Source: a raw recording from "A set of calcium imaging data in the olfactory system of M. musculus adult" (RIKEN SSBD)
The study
The authors use in vivo two-photon imaging of GCaMP in adult mice to record olfactory sensory neurons, their axon terminals in olfactory bulb glomeruli, and mitral/tufted cells, comparing activity during nasal airflow and during odors at several dilutions.

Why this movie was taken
It is one of a series of odor recordings, many of them narrow strips scanned fast to follow single sniff cycles. A tracheotomized mouse receives artificial sniffing (one cycle per 0.6 s, inferred) and benzaldehyde 1:100 (read from the file label) for 12 s. GCaMP3 reports calcium in mitral/tufted cells, probably their dendrites in glomeruli (inferred). Stimulus times were not recorded; onset near 55 s, hence an end near 67 s, is only an estimate. Both panels show the same 175 x 24 µm strip. Top: fluorescence in gray, fixed contrast. Bottom: blurred dF/F against the mean of 48-53 s (black no change; red, yellow, white increasing; blue, cyan decreasing). Each of 248 frames averages 4 scans, 0.113 s apart, from 48.0 to 75.8 s of an 81 s recording. Motion and bleaching are not corrected. The recording was not chosen for its content.

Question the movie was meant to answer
Does mitral/tufted cell calcium change around the odor exposure and with the sniff cycle, and if so where in the strip, when and in which direction?

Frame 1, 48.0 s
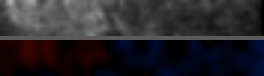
Mitral and tufted cells carry the olfactory bulb's output. Each typically sends its apical dendrite into one glomerulus, where it receives glutamate from the axons of sensory neurons that share one odorant receptor; periglomerular and other interneurons shape that input. When the dendrites depolarize, calcium enters through voltage-gated channels and NMDA receptors, and GCaMP3 brightens, lagging and smoothing the electrical activity. Artificial sniffing may itself pace these cells, because many sensory neurons respond to airflow pressure as well as odor. Benzaldehyde will test whether odor adds to, suppresses or reshapes that rhythm, and whether neighbouring glomeruli differ.

The strip crosses a brighter, densely labelled patch about 70 µm wide, probably dendritic tuft in one glomerulus, and a dimmer, mottled territory beyond a dark gap with a thin oblique process. The brightness difference may reflect indicator expression, dendrite density or focal depth as much as resting calcium.

The system is in its pre-odor state, some 7 s before the estimated onset. Calcium sits slightly above its baseline mean in parts of the bright patch and slightly below it across most of the dim territory. This could be a moment in the sniff cycle, spontaneous activity or slight tissue motion; one frame cannot tell.

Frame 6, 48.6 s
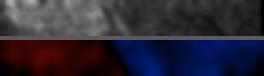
Before odor, the two territories appear to alternate, one gaining calcium while the other loses it, within about the length of one artificial sniff. The bright, probably glomerular patch falls slightly below its mean by 48.1-48.2 s as the dim territory rises above its own. Both are mixed near 48.3 s, then reverse: by 48.6 s the patch is above its mean and the dim territory is more clearly below. The sign changes along the dark gap, as expected if the gap separates two groups of dendrites with different inputs.

Airflow-driven sensory input could excite the two groups at different phases, or interneurons could delay or suppress one. In other recordings, mitral and tufted cells prefer different sniff phases, partly through inhibition. The return to the 48.0 s pattern makes a sniff rhythm more plausible, but the swings are small and this is one cycle. Focus shifts from breathing or pulse could also move the two regions oppositely; repetition at 0.6 s would favour sniffing.

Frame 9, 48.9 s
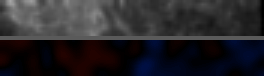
Before odor, the contrast between the two territories relaxes without reversing. The bright, probably glomerular patch loses its modest calcium elevation, reaching a patchy level around or slightly below its mean at 48.8 s, then regains a faint, uneven rise by 48.9 s. The dim territory climbs from clearly below its mean to near it, with only isolated spots above.

If sniffing drove the 48.1-48.2 s pattern, it should recur near 48.7-48.8 s. The patch's shallow dip fits that timing, but the dim territory does not rise above its mean as it did then, so the earlier suggestion of a regular alternation is weakened. Sensory drive and local inhibition may vary from one sniff to the next, and GCaMP3 would blunt rapid swings. Equally, these changes are close to frame-to-frame flicker, and small focus shifts could produce them. More cycles are needed before calling this sniff-locked.

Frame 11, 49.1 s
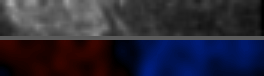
The two territories move apart again before odor, and this return of the opposed state about 0.5-0.6 s after the one at 48.6 s restores some support for a sniff-paced rhythm that the last note had weakened. The bright, probably glomerular patch moves first: by 49.0 s most of it is modestly above its mean, strongest beside the dark gap, and by 49.1 s the rise is more even. The dim territory falls over both steps, from near its mean to clearly and broadly below it, by about a tenth, while the gap stays near baseline.

Airflow-driven sensory input probably excites the patch's dendrites as interneuron inhibition or waning drive lowers calcium across the gap. Strands inside the patch look sharper from 49.0 s, as they would if the dendrites themselves gained calcium above a constant haze. The tissue hardly moves sideways, by less than about 0.1 µm, so only a rhythmic shift in depth remains as a movement explanation.

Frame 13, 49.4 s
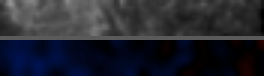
Still before odor, the two territories converge and their order weakly reverses, a third turn at about the spacing of artificial sniffs. The bright, probably glomerular patch loses its elevation first: at 49.2 s it is patchy around its mean, with a rise remaining beside the dark gap, and by 49.4 s most of it is slightly below, most clearly on the side away from the gap. The dim territory recovers over both steps from broadly low to near its mean, with a few spots above.

Patch dips near 48.1-48.2, 48.8 and now 49.4 s make a roughly 0.6 s rhythm more credible, while the dim territory's smaller rebounds since the first suggest its drive varies between cycles. Airflow-driven input waning in the patch as inhibition lifts across the gap could produce this. Yet the patch loses its signal quickly for GCaMP3, and its internal strands change in sharpness again, so sniff-coupled tissue movement could produce the same period.

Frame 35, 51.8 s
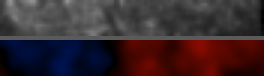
Before the estimated odor onset, the two territories keep cycling, and the dim one ends with its broadest, strongest rise so far, about 10% above its mean. At 49.8 s its calcium is low while part of the bright, probably glomerular patch is slightly raised. By 50.6 s the order has reversed, and the same reversed order appears again, more strongly, at 51.8 s. Those two dim-territory highs lie two sniff lengths apart and fit the earlier 0.6 s rhythm, as does the 49.8 s low.

The territories are not mirror images, however: both sit slightly below their means at 51.0 s and modestly above at 51.4 s. Across this interval each repeats every 0.6 s, and the patch crests about 0.2 s after the dim territory, roughly a third of a cycle. So they oppose each other through much of the cycle but briefly rise or fall together. A fixed lag weakens the idea of a reciprocal exchange through inhibition and suits airflow drive arriving at different sniff phases in two groups of dendrites. At 51.8 s a small spot beyond the gap also stands out more sharply, which could be an active process or one moving into focus. The rise precedes the estimated odor by about 3 s, so it is probably not an odor response.

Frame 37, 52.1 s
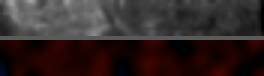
Still before the estimated odor onset, the dim territory's strongest rise collapses within about a quarter of a second while the bright, probably glomerular patch recovers, so the two end close together. The patch moves first: by 51.9 s it has returned from broadly low to near its mean while the dim territory stays raised, most clearly around the small spot beyond the gap. By 52.1 s the patch is slightly and broadly above its mean, and the dim territory is only faintly and unevenly raised.

The rise was therefore a brief swing, not the start of a sustained response. The patch crests about 0.2 s after the dim territory, the same delay as in the cycles before, so both are probably answering one sniff at different phases. The small spot blurs as it fades, which a process leaving focus could also produce. The tissue shows no matching sideways movement, though, so sniff-coupled movement would have to be in depth.

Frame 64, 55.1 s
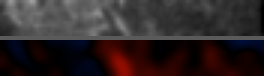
Around the estimated odor onset, a new and more local signal appears: the thin oblique process beside the dark gap brightens, reaching by 55.1 s a larger rise than any seen so far. It was near baseline at 54.5 s. Before that, the dim territory was high and the bright, probably glomerular patch mostly low at 52.5, 53.1 and 53.6 s; both were mixed at 54.1 s and opposite at 54.5 s. Given the spacing of these moments, this fits the 0.6 s sniff rhythm better than a sustained rise.

About one sniff after 54.5 s, at a similar phase, the dim territory is patchily raised instead of low, and the patch is slightly below its mean. The process is probably a mitral/tufted dendrite, and benzaldehyde may have begun to depolarize it while leaving the patch unrecruited. But it also looks sharper, so it may have moved into focus, and onset time is uncertain. Persistence or recurrence through the odor would favour a response.

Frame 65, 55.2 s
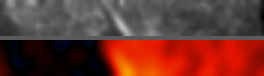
The dendrites on the dim side of the gap now gain calcium together, in what is probably the start of the benzaldehyde response. Within one 0.11 s frame, the dim territory goes from a faint, patchy rise to a strong one along its whole length, well beyond any earlier swing. The oblique process that brightened first remains strongest, so its signal at 55.1 s now looks like the leading edge of a wider activation rather than an isolated event.

The bright, probably glomerular patch stays near its mean, and the rise stops sharply at the gap. Receptor-specific sensory input to one group of mitral/tufted dendrites would explain this: glutamate depolarizes them and calcium enters, while the patch's inputs respond weakly or later. A focus shift may contribute, since the process looks sharper and the patch's edge by the gap dims, but it explains such a broad, large rise less well. Persistence beyond one sniff would strengthen the odor reading.

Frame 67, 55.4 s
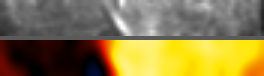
The dendrites beyond the gap are being driven much harder, probably by benzaldehyde, and their calcium is still climbing at 55.4 s. The rise goes from strong to several times larger in two frames, with the bigger step by 55.3 s and apparent slowing after that. The side next to the gap leads, the rest nearly catches up by 55.4 s, and the far edge lags. Territory that was dimmer at rest now outshines the patch, so its earlier dimness reflected low resting signal rather than too few labelled dendrites.

Such a nearly joint rise across about 100 µm fits one glomerular tuft whose mitral/tufted dendrites share receptor-specific glutamate input, with weaker drive or poorer coverage at the edge. The mottled pattern and the oblique process brighten in place, which argues against a focus shift as the main cause. The patch shows only a faint, uneven rise and a small low spot by the gap, so it is hardly recruited so far. The rise still spans less than one sniff, so whether it outlasts the cycle remains open.

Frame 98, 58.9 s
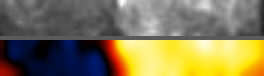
The glomerular dendrites beyond the gap hold high calcium for about six sniff lengths and pulse with every sniff, so benzaldehyde adds to the airflow rhythm instead of replacing it. Calcium crests every 0.6 s, first at 55.4 s and highest at 56.0-56.6 s, near 120% above baseline, and falls to roughly 80-95% between crests. The crests ease to about 105% by 59.0 s with the same mottled spots bright, so the sag is mild. Receptor adaptation or growing inhibition could explain it.

The oblique process, first to brighten, is also first to fade: strong until 56.8 s, much weaker by 57.3 s and level with its surroundings by 57.9 s. In three repeat trials it leads and fades at nearly the same times, so a transiently responding cell is more likely than random drift.

Meanwhile the bright patch slides to 5-10% below its mean, its strands fading most, and its remaining weak ripple falls nearly into step with the neighbour, as haze from it would. Lateral inhibition is plausible. In other recordings, though, suppressed mitral/tufted calcium usually came with less glutamate (PMC8059884), so reduced airflow-driven input is equally plausible.

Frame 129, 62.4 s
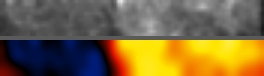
The glomerular dendrites beyond the gap slowly lose calcium while benzaldehyde is probably still flowing, so their response is adapting rather than ending, and every sniff still adds a pulse. From 59.0 to 62.0 s the crests fall only from about 105% to 93% above baseline, the troughs from about 79% to 62-65%. The apparent recovery near 61.3 s is one of these crests, and the low values near 62.3 s are a trough. The loss is uneven: a narrow zone in mid-territory and the lower part of the far side fall most, while the side next to the gap holds better. Bright spots dim in place, which argues against movement as the main cause.

Sensory neuron adaptation probably lowers the shared glutamate input: in mice given 30 s of odor, habituation of glomerular responses was traced to reduced sensory input (PMC4585128). Local inhibition or differences between mitral and tufted dendrites could make the loss patchy.

The bright patch stays about 5% below its mean without further decline, making bleaching a less likely explanation for the neighbour's loss. It hardly recovers as its neighbour weakens, so lateral inhibition gains no support here.

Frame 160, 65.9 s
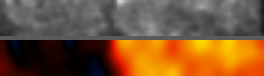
The glomerular dendrites beyond the gap settle into a nearly steady, sniff-paced response, probably still under benzaldehyde, while the bright patch climbs back to its pre-odor level. Each 0.6 s cycle lifts calcium from a trough of about 60-65% to a crest of about 90% above baseline, so the lows at 63.5 and 65.9 s and the high near 64.5 s are phases of a sniff, not adaptation and recovery. Underneath, the cycle mean slips only from about 80% to 72%, most of it in the last second. Glutamate input therefore still arrives with every sniff, and most of the adaptation came earlier. Two spots away from the gap stay brightest in the troughs, so clearance or drive probably differs among dendrites.

The patch rises from about 4% below its mean to about 4% above it, with a low spot lingering by the gap. This argues against bleaching as the cause of its earlier fall. Its neighbour has weakened little meanwhile, so simple release from lateral inhibition explains the recovery poorly; fading suppression of its own input or weak late excitation could also produce it. Within each cycle the patch now rises together with its neighbour, partly perhaps through out-of-focus light.

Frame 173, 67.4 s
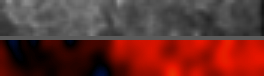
The glomerular dendrites beyond the gap are now probably losing their benzaldehyde drive. Two more sniffs refill them after the 65.9 s trough, to crests of about 80% above baseline at 66.1-66.2 and 66.8 s, with a trough near 50% between. Then calcium falls without a break, to about 44% at 67.1 s and 24% by 67.4 s.

The 67.1 s fall alone could be another sniff trough, but a crest was due near 67.4 s and calcium is lower still. The missing refill fits odor removal near the estimated 67 s: receptor input stops, glutamate release drops and calcium is cleared. The fall is smooth, halving in about 0.3 s, and three repeat trials lose calcium at nearly the same rate and time. The whole territory dims together with its mottling in place, so focus drift is unlikely to be the main cause.

The bright patch rises faintly at 67.1 s and falls back by 67.4 s, giving no clear sign of lasting release from lateral inhibition.

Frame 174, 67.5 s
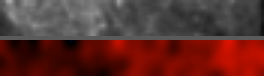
The glomerular dendrites beyond the gap keep losing calcium, which strengthens the reading that benzaldehyde drive has ended. This moment falls about one sniff after the high state at 66.9 s, so at a similar phase the expected refill is missing. Glutamate release from sensory axons has probably dropped, leaving pumps and exchangers to clear dendritic calcium.

The loss is uneven. The territory as a whole falls from about 24% to 18% above baseline, continuing the same smooth decay. Its middle loses about a third of its remaining rise in this frame, while the far side loses less, perhaps because its dendrites had longer-lasting drive or clear calcium more slowly. Two bright spots at the lower edge also fade from view as the bright patch's border grows clearer, but no step in the decay suggests that a tissue shift adds much.

The patch rises faintly, to about 8% above its mean. This is within its usual sniff-paced range and so is weak evidence for release from inhibition.

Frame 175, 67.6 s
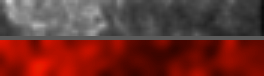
The two glomerular territories exchange rank for the first time since the response began: the bright patch gains calcium signal across nearly its whole width while the odor-driven dendrites beyond the gap sink toward baseline. The patch goes from about 8% to 23% above its mean within one frame, its broadest and strongest rise so far, so the small gain at 67.5 s may have been its start.

Lateral inhibition lifting as the neighbour falls silent could let airflow drive the patch's mitral/tufted dendrites more strongly, and an off-response to benzaldehyde is also possible. The rise comes when the patch's own pre-odor sniff rhythm would next crest, so a sniff probably triggers it. The patch's strands sharpen as they brighten, as active dendrites above a constant haze would. No sideways shift accompanies this, and three repeat trials show the same rise at nearly the same time, so a chance focus shift is a weaker explanation.

Beyond the gap, the remaining elevation is about 13%, weak and patchy, and slightly higher at the far edge. It continues the earlier decay without a step. A patch rise outlasting one sniff would favour release from inhibition or another lasting change.

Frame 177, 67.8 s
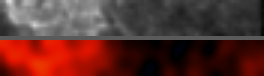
The bright, probably glomerular patch is now the active territory, while the dendrites beyond the gap complete most of their return to baseline. The patch's mitral/tufted dendrites rise steeply to a peak at 67.7 s, well above any of their earlier swings, then ease only slightly by 67.8 s, with the gain ending at the gap. So large a rise, just as the neighbour falls silent, favours rebound from lateral inhibition or a benzaldehyde off-response, with airflow supplying the drive. It has lasted less than one sniff, so persistence is untested.

Beyond the gap, calcium falls at both steps. By 67.8 s mid-territory is at its pre-odor mean, with a few spots slightly below, and the far edge holds a faint remainder, as expected when odor input has stopped and calcium is being cleared.

The oblique process becomes visible again without a matching calcium rise, probably because its surroundings dimmed or it moved back into focus. A focus shift may therefore enlarge both opposite changes, but seems too small to explain the patch's whole rise.

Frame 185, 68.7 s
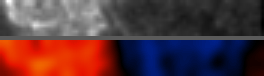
The two territories now hold opposite post-odor states: the bright patch's mitral/tufted dendrites stay strongly elevated, while most dendrites beyond the gap fall below their pre-odor level. The patch's rise passes the persistence test, lasting about 1.1 s. It ripples on the way, dipping at 67.9 s, peaking at 68.3 s and dipping again at 68.6 s before recovering, a spacing that fits airflow-paced input on a raised baseline. Simple release from inhibition should only restore the pre-odor level, so rebound excitation or a benzaldehyde off-response is more likely.

Beyond the gap, the undershoot spreads by 68.3 s and persists, sparing only the far edge. Adapted sensory neurons may respond less to airflow, or inhibition may outlast the odor. This territory does not rebound when the patch dips at 68.6 s, unlike some pre-odor swings, which argues against fast reciprocal exchange. A lasting focus shift could still exaggerate the opposition, and bleaching the undershoot.

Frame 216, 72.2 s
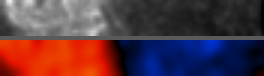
The opposed post-odor states hold for another 3.5 s, so the bright patch has entered a plateau, not a brief rebound, and it pulses with every sniff. Calcium crests every 0.6 s, near 50% above baseline, and falls to about 30-35% between crests. The crests grow until about 70.1 s and then level off; the lower value at 72.2 s is a trough. The patch's mitral/tufted dendrites therefore keep admitting calcium, perhaps because airflow drives them more effectively after benzaldehyde: their swing is now about twice its pre-odor size.

Beyond the gap, the undershoot deepens slightly, from about 10% to 14% below baseline, and the far edge loses most of its faint remainder, as slow calcium clearance would predict. The sniff ripple there has all but vanished, although the patch pulses strongly. Movement shared by the whole strip would have rippled both. Adapted sensory neurons answering airflow poorly, or lasting inhibition, could silence these dendrites, with bleaching adding to the fall.

The patch brightens in the same strands that were visible before odor, and three repeat trials reach a similar plateau, so a lasting focus shift is now a weaker alternative.

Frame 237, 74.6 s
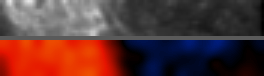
The glomerular dendrites beyond the gap now begin to recover from their post-odor undershoot, while the bright patch's mitral/tufted dendrites remain strongly elevated. The recovery is slow and uneven: calcium stays about 14% low through 73.0 s, then climbs from about 73.4 s. By 74.6 s the zone next to the gap and the far edge are near their pre-odor mean, while the territory between them is still some 5-10% low. Sensory neurons regaining airflow sensitivity after adaptation, or fading inhibition, could produce this. Bleaching would not reverse, so it now looks a less likely main cause than I suggested.

The patch's plateau ripples instead of decaying. It crests every 0.6 s, at about 50-57% above baseline, and falls to 31-37% between; the lows at 72.2, 73.4 and 74.6 s are troughs of that ripple. Airflow-paced input on a raised baseline would predict this.

The neighbour recovers without any lasting loss in the patch, which argues against tight reciprocal inhibition. It also weakens one lasting focus shift as the shared cause, since the oblique process stays sharp, though slow drift could still contribute.

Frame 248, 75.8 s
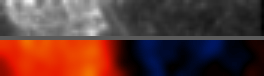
The bright patch's mitral/tufted dendrites end the movie on their post-odor plateau, still pulsing with each sniff: calcium signal is high at 74.8 s, lower at 75.0-75.2 s, high again at 75.3-75.5 s and lower by 75.8 s. Peaks and troughs recur at close to 0.6 s, as airflow-paced glutamate input would predict. The swing, from about 37% to 57% above baseline, rides on a level that stays raised more than 8 s after the estimated odor end. Continued calcium entry therefore seems likelier than slow GCaMP3 decay, although sniff-coupled movement could add to the ripple.

Beyond the gap, the undershoot keeps shrinking slowly, to about 5% below baseline. The zone next to the gap and the far edge have returned to their pre-odor level, while low bands persist between them. No matching rhythm is clear here, perhaps because adaptation or inhibition still weakens airflow drive; movement shared by the strip should have rippled both territories. Overall, the neighbouring glomerular territories probably respond oppositely in time: one during benzaldehyde, the other after it.

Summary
Mitral/tufted dendrites receive glutamate from sensory axons within glomeruli, shaped by interneurons, and GCaMP3 reports the resulting calcium with smoothing. The strip crosses two territories separated by a dark gap, probably dendrites of two glomeruli. Before odor (48.0-54.9 s) both cycled weakly every 0.6 s, the initially brighter patch cresting about 0.2 s after its dimmer neighbour. From 55.1-55.2 s, near the estimated benzaldehyde onset, the dimmer territory activated almost as a unit. It peaked near 56.0-56.6 s, about 120% above baseline, and pulsed with every sniff until 66.8 s, while its crests adapted to about 80%. The patch meanwhile sank 5-10% below baseline, its own rhythm weakened, and it recovered by 65 s. From 66.9 s the driven dendrites lost calcium smoothly, halving in about 0.3 s, then undershot by up to 14% with almost no sniff rhythm. The patch rose from 67.6 s to a plateau near 45%, pulsing strongly with each sniff to 75.8 s, while its neighbour largely recovered. Three repeat trials show the same sequence. Neighbouring territories thus responded in opposite periods, probably through different receptor input, with inhibition possible.

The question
Yes. Calcium rises strongly and only beyond the gap from 55.2 s, stays high and decays from 66.9 s. The patch shows a small decrease during odor, then a sustained increase (67.6-75.8 s) as its neighbour falls below baseline. Stimulus times were not recorded, but four trials agree on onset and offset within about 0.3 s. Sniff-period modulation is also clear: a 1.67 Hz rhythm appears in both territories before odor, strongly beyond the gap during odor (for example a 124% crest at 56.0 s and a 94% trough at 56.3 s), and strongly in the patch afterwards. It nearly vanishes beyond the gap after odor while the patch still pulses, and sideways movement at this rate is below about 0.1 µm, so movement cannot explain it all. No airflow trace is available, so the sniff's exact phase is unknown, and depth movement could still shape the small pre-odor swings.

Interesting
1. The patch gains calcium after its neighbour stops, holds it for over 8 s and doubles its sniff swing. This could be an off-response, rebound excitation or facilitated airflow drive. The rise recurs in all four trials and follows the same strands as before odor, so I am fairly confident it is neural; its mechanism is open. Imaging glutamate release in the same glomerulus, and pausing airflow after odor, would test this.

2. The odor-driven dendrites fall below their pre-odor level and nearly lose their sniff rhythm, then largely recover. Sensory adaptation, as found after longer odor exposure (PMC4585128), or lasting inhibition could do this; bleaching would not reverse. My confidence in a neural cause is moderate to high. Varied odor durations and imaging of sensory axon terminals would separate these.

3. The patch's suppression during odor could be lateral inhibition, but elsewhere suppressed mitral/tufted calcium usually accompanied reduced glutamate (PMC8059884), so a loss of airflow-driven input is equally plausible. Haze from the active neighbour may hide part of it. Glutamate imaging would decide.

4. The oblique process brightens first (55.1 s) and fades by about 57.9 s while nearby dendrites stay active, with nearly the same timing in all four trials. It may belong to a cell with a faster, more transient response, perhaps a tufted cell. My confidence is moderate for the transient response and low for the cell type. Sparse labelling with fast volumetric imaging could trace its cell.

